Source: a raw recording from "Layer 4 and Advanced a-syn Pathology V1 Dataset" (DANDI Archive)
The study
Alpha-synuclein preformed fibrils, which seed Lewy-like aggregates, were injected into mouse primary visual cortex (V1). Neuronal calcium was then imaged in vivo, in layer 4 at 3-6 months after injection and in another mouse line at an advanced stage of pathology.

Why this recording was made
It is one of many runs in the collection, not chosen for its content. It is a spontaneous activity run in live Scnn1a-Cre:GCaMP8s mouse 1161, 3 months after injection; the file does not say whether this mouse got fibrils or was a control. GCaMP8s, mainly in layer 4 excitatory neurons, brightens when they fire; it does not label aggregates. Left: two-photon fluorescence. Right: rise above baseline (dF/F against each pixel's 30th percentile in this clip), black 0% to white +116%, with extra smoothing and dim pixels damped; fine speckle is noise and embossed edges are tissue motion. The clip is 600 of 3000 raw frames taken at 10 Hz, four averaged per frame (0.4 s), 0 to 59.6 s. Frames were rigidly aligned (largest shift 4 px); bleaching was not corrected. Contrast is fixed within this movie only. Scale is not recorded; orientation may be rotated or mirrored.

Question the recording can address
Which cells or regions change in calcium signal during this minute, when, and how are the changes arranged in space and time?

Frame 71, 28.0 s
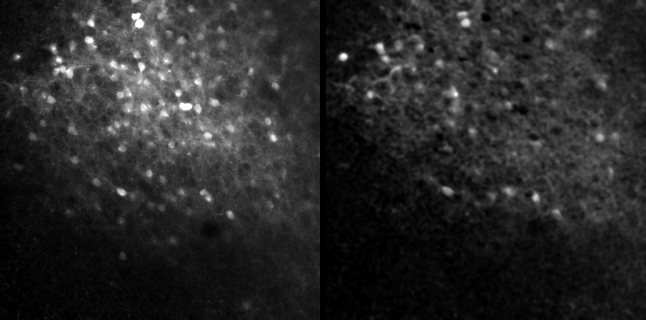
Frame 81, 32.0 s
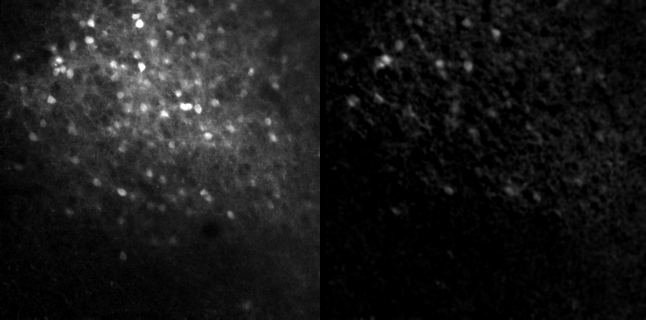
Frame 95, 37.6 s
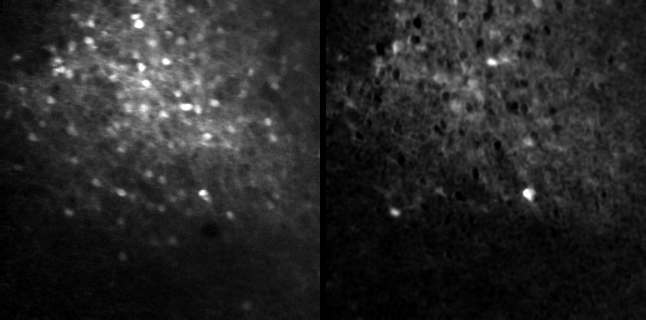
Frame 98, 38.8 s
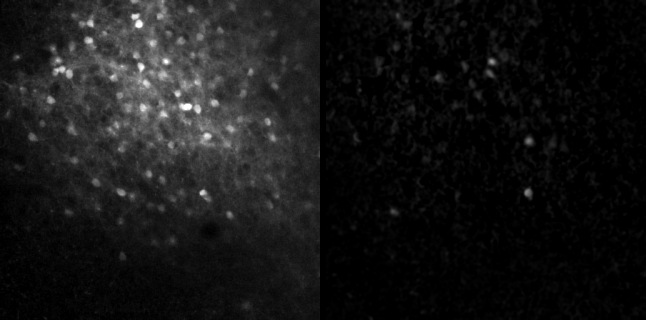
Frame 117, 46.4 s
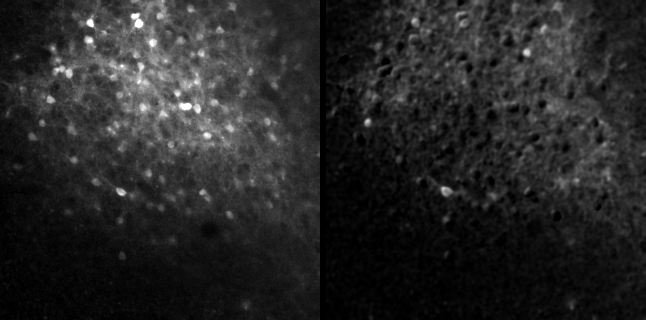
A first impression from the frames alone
One outlying neuron is lit before several shared rises and is among the few signals in two deep silences. Seen: this soma is intense at 26.8 s while the neuropil is still low, and again at 58.0 s before the mesh recovers. What looks like the same soma is one of the few visible signals at 35.6 s and 54.4 s, each about 0.8 s before the next rise (36.4 s weak, 55.2 s strong). That weakens the note that no cell was active before the 55.2 s jump. Inference: the cell may receive shared drive early, have a low threshold, or be another cell class or depth. It need not trigger anything. It also outlasts events (18.4 s), so leftover calcium could explain some cases, and four selected cases are weak evidence.

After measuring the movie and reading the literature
Very active outlying neuron not shown to lead
A very active neuron at the edge of this mouse visual cortex recording makes two small calcium blips during network silence, before 2 of 7 returns of shared activity, which is no more often than its own activity would give by chance, so it is not shown to lead.

The deciding test, timing over the full five-minute 10 Hz recording, could not be run: this clip is 600 of 3000 raw frames averaged in fours. What follows concerns one soma in one minute, compared with 249 others.

The part about silence holds. At 35.2 s and 54.4 s the soma brightens by about 25% in one 0.4 s frame while the network is near its lowest. It has the largest step and highest level of 250 cells both times, whichever neuropil correction is used. It was at baseline first and kept its position and width, so leftover calcium or a neighbour is not the cause. The blips are small, 3.3 to 3.7 noise units, missed by a stricter rule, and axial movement cannot be excluded. Display processing, which turns signals below baseline black, exaggerates how alone the cell looks, but the blips survive in the left-panel fluorescence.

A consistent lead is not supported. The cell steps up before 2 of 7 ends of quiet runs; copies of its own trace shifted in time do so three times on average (p=0.85), and four other cells also reach two. Its best lag is zero, leaning slightly late, and its change before rises is no larger than chance (p=0.74). Of 12 large steps, neuropil was already high one frame before in 7, and none fell in silence.

Some measures point the other way. At 26.8 s and 58.0 s the cell jumps by +0.73 and +0.98 while neuropil has barely begun to recover from a brief dip. Averaged over 19 neuropil minima, its first-frame recovery exceeds chance (p=0.007), although only those 2 of 19 are large and it does not rise into the minimum itself (p=0.88). Threshold crossing also ranks it early, partly because of activity left from previous events. These results fit fast recovery of a very active cell within active periods as well as a low threshold. A lead of about 0.8 s would be only weakly detected, and one under 0.4 s not at all.

The simplest account is the most variable cell in the field, coupled to the shared state (correlation about 0.6), with occasional activity of its own. Whether selection alone created the apparent lead is inferred. Cell class and any fibril effect are untested. None of five other movies has one cell stepping before separate rises; this field was not found in them.

Varied network coupling of V1 neurons is established (PMC6557841), and burst leaders are described in culture (PMC3704672). The record reports no single-cell timing, and no source paper was found.

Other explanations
1. A genuinely early or low-threshold neuron: about 10%. For: two blips, fast recovery after 2 of 19 dips (p=0.007 averaged), early onset rank. Against: 2 of 7 quiet ends (p=0.85), zero lag, no step into the minima (p=0.88), 0 of 12 large steps in silence.
2. Motion or focus artefact for the two small blips: about 10%. For: residual alignment shift jumps by about 0.8 px at 54.4 s, and the blips are only 3.3-3.7 noise units. Against: stable centroid and width, wide-aperture flux rises. Axial motion cannot be tested.
3. Leftover calcium: excluded for 35.2 and 54.4 s; correct for 18.4 s, when it decays from 1.06 at 18.0 s to 0.19 at 19.2 s.
4. A different cell class or depth: untestable; the indicator is mainly in layer 4 excitatory cells.
5. Fibril-related hyperactivity: untestable; the treatment of this mouse is not stated.
Rivals 4 and 5 and anything else share the remaining 10%.

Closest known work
PMC6557841 (opened, passages), nearest: awake mouse V1 layer 2/3 calcium imaging; pyramidal cells have a broad continuous range of coupling to neighbours, and inhibitory classes differ. Same: spontaneous V1 activity and cell-to-cell coupling. Differs: zero-lag correlation, other layer; no early-cell claim in the passages read. What is left as new here: nothing established, only one layer 4 field's example of a highly active coupled cell.
PMC3704672 (opened, short abstract): "burst leaders" in cultured cortical networks consistently fire first. Same: the idea proposed. Differs: culture, electrodes, many bursts; our cell does not show that consistency (2 of 7).
PMC8643497 (opened, passages): fibril-seeded mice show more spontaneous activity and synchrony in somatosensory layer 2/3. Differs: area, layer, group comparison; our mouse's group is unknown.
PMC13171287 (not opened, abstract): strongly and weakly coupled cells and cortical states in macaque V1/V4.

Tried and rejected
Leftover calcium for the two blips: rejected. A different cell: rejected by stable centroid. Saturation: at most 2 clipped pixels, only at large peaks, none at the blips. Neuropil weight: same at 0, 0.7, 1.0. First ROI off-centre by about 3 px with no quiet onset over threshold; re-centred in a check. My earlier statement that 10 of 12 large steps follow high neuropil was wrong: 7 of 12 do. Threshold-onset ranking not used as main evidence because previous events leak into its window. Matching the field in the same mouse's other movies: best 0.18 against 0.999 for the positive control. Full-run lag at 10 Hz: not possible with the data supplied.

